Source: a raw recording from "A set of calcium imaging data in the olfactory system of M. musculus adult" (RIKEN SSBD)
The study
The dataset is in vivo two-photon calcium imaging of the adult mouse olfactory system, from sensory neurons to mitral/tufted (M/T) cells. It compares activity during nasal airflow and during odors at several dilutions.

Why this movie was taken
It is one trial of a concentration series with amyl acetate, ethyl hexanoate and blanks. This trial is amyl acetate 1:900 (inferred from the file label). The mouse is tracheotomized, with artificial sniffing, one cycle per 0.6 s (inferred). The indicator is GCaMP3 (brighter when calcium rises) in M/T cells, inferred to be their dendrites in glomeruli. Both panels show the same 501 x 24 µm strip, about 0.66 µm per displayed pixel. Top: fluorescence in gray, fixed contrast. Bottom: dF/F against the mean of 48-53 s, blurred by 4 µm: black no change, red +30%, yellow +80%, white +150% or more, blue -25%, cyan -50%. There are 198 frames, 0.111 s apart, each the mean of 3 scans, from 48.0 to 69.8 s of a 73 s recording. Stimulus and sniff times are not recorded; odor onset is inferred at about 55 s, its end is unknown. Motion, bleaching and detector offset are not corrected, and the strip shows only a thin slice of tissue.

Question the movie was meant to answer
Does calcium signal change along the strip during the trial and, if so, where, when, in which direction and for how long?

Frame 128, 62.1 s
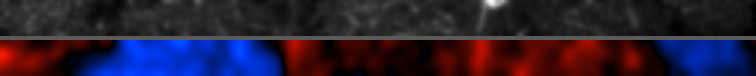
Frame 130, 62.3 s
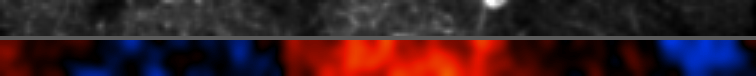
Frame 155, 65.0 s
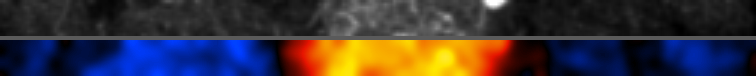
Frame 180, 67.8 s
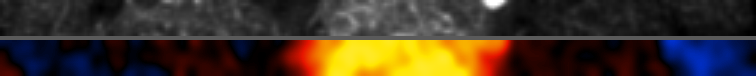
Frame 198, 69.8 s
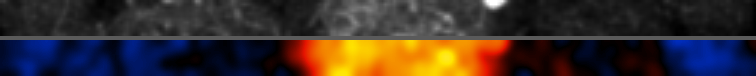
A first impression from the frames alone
A second, longer excitation begins in one glomerulus as odor-evoked excitation ends elsewhere. Frames: this territory rises at 55.1 s, fades to sniff-sized swings by about 58 s, then from 62.3 s climbs again to about 94% and is still at 66-85% in the last frames. No other territory does this, and the far end has already collapsed. Established: M/T glomeruli can respond less at higher concentration, and off-responses exist in olfactory bulb. Inference: a falling residual concentration may pass through this glomerulus's preferred range, or inhibition may have been released. More than 7 s is long for simple rebound. The second wave is the clearest event the background does not explain.

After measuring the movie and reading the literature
One glomerulus fires again after odor ends
In four of four odor trials from what appears to be one mouse and field, but not in the one blank, one patch of mouse olfactory bulb output dendrites responds at odor onset, falls back, then becomes active again as or after its neighbors stop, in rhythm with the artificial sniffs and until the excerpt ends.

Untested first: there is no valve or odor record, no receptor-terminal imaging and no repeat of one stimulus. That the wave follows odor offset is inferred from other territories falling; its cause is open.

The event itself is real. In amyl acetate 1:900 one glomerular territory (A) rises at odor onset (0.59), sinks to 0.05 at 60-61 s while left, B and far-end territories remain active, then climbs from about 62 s to 0.73-0.74 and is still 0.65 at the end; 23 no-odor blocks stay within 0.010. In-plane motion is below 1 px and texture is kept. Averaging three scans or cutting a thin strip could hide the wave's surroundings and its end, but would not create it.

It repeats in 4 of 4 odor trials and is absent in 1 of 1 blank. The second peak exceeds the first in both amyl acetate trials (1.31x, 1.13x) and is smaller in both ethyl hexanoate trials (0.65x, 0.32x). In amyl acetate it starts at 62.1-62.3 s, among the falls of the neighbors. In ethyl hexanoate A is silent near 64.6-64.8 s and returns at 65.7-66.3 s, seconds after the steepest falls of B and the far end. There the left territory also shows a smaller post-odor rise, so A is not the only post-odor responder.

Relative to its first peak, A is more suppressed at the stronger dilution in 2 of 2 odors. The second wave follows each sniff (4 of 4), 87-137 ms later in the cycle than late in the odor; that value is weakly founded for Ehx 1:300. Since A has almost no sniff swing in the blank, leftover odor driving a sensitive glomerulus, once out of its suppressing range, is my first choice (about 45%). Against it: both amyl acetate dilutions return 7.0-7.1 s after onset, the half-rise is later for the weaker one, and the plateau declines only 3-4% per second. Release of inhibition (about 33%) explains the amyl acetate timing but not the ethyl hexanoate gap or the +0.54 correlation with B in Ehx 1:900. The phase shift cannot decide, because suppressed territory P shifts too.

The nearest paper opened, PMC13066794, already shows seconds-long post-odor activity in such glomeruli. What remains is an ON-then-again-after response in one glomerulus across two esters and two dilutions each, in one field. The source paper was not available, and 'Fig6-S6' suggests it may plot these traces. The first reader's observation stands; its two mechanisms remain unseparated.

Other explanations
1. Release from odor-evoked bulbar inhibition, with or without cortical feedback (about 33%). For: in 2 of 2 Aa trials A's rise falls among the steepest falls of L, B, E and the flanking strip (61.1-62.3 s), with smoothed correlations over 60-70 s of -0.95 (L), -0.97 (B) and -0.93, -0.88; equal return at both Aa dilutions; L rebounds after suppression in 2 of 2 Ehx trials. Against: in 2 of 2 Ehx trials A returns 2-5 s after the steepest falls of B and E; the correlation with B is only -0.53 in Ehx300 and +0.54 in Ehx900; A was not below baseline in Aa; clean-air drive in A is tiny unless its gain rises greatly. 
2. Sensory-neuron recovery from adaptation or high-dose block (about 12%, overlaps the best explanation): fits the dose-dependent fall; untested, terminals not imaged. 
3. Renewed odor delivery or valve fault (about 5%): against, other ON territories stay at or below baseline and return time depends on the odor (62.1-66.3 s); a very dilute contaminant cannot be told from leftover odor. 
4. Sniff-independent persistent mitral activity (about 4%): against, 4 of 4 sniff-locked. 
5. Motion, focus, bleaching, display (about 1%): see checks.

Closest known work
Nearest opened: PMC13066794: M/T glomerular dendrite imaging in mice; OFF responses after 5 s odors, anticorrelated with ON, odor information for 10-55 s, release of inhibition proposed. Same: post-odor glomerular excitation lasting seconds; L in the Ehx trials fits its suppressed-then-excited pattern. Left as new: one glomerulus excited at onset and again afterwards, sniff-locked, for two esters and two dilutions of each; that paper says concentration effects were not tested. 
PMC11908152 (passages): M/T glomeruli non-monotonic in concentration, explained by intra- and interglomerular inhibition; it says this is not rapid adaptation but a smaller response, whereas A peaks and then falls. No post-odor wave in the passages read. 
PMC4219419: mitral cells occasionally show off-responses, none seen in almost 1000 tufted cell-odor pairs. 
PMC6397952 (abstract and passages): a subset of M/T cells prefer concentration decrements over single sniffs. 
PMC4672005 (passages): responses to lower concentration are delayed by a 2.9 ms median in awake mice; it cites about 50 ms per tenfold dilution under anesthesia. Our shifts of 87-137 ms are larger. 
PMC8059884 (passages): diverse glutamate input dynamics. PMC3610170 (passages): apparent offset responses from sniff bursts, unlikely here given the steady 0.6 s rhythm. PMC4585128 (passages): habituation from reduced input after 30 s odor. 
PMC3761593 (odor afterimage) and PMC6666444 (peripheral adaptation) could not be opened; the first may contain the same response type.

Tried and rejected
Drift, saturation, repeated frames and focus change (texture): no support. Noise: 23 no-odor blocks within 0.010. Late drift common to all trials: blank flat. Averaging: each frame averages 3 scans (0.111 s), giving about 5.4 samples per sniff; this limits phase detail but cannot create a multi-second rise in one territory. Baseline normalization: the rise is also seen in the gray panel. Excerpt: the strip is 24 um deep and the excerpt ends at 69.8 s, so the wave's end and glomeruli outside the strip are unseen. Detector offset and display black level make dF/F size uncertain (0.94 panel, about 1.5 sniff-averaged gray), not its sign or timing. Carry-over between trials: not testable, display scaling seems to differ. Another dilution (file 13): not in the list. Reciprocal inhibition from B: wrong sign in Ehx900. Return time scaling with Aa dilution: not seen. Earlier wording that the second wave equals the onset response was wrong for 2 of 4 trials and is corrected.

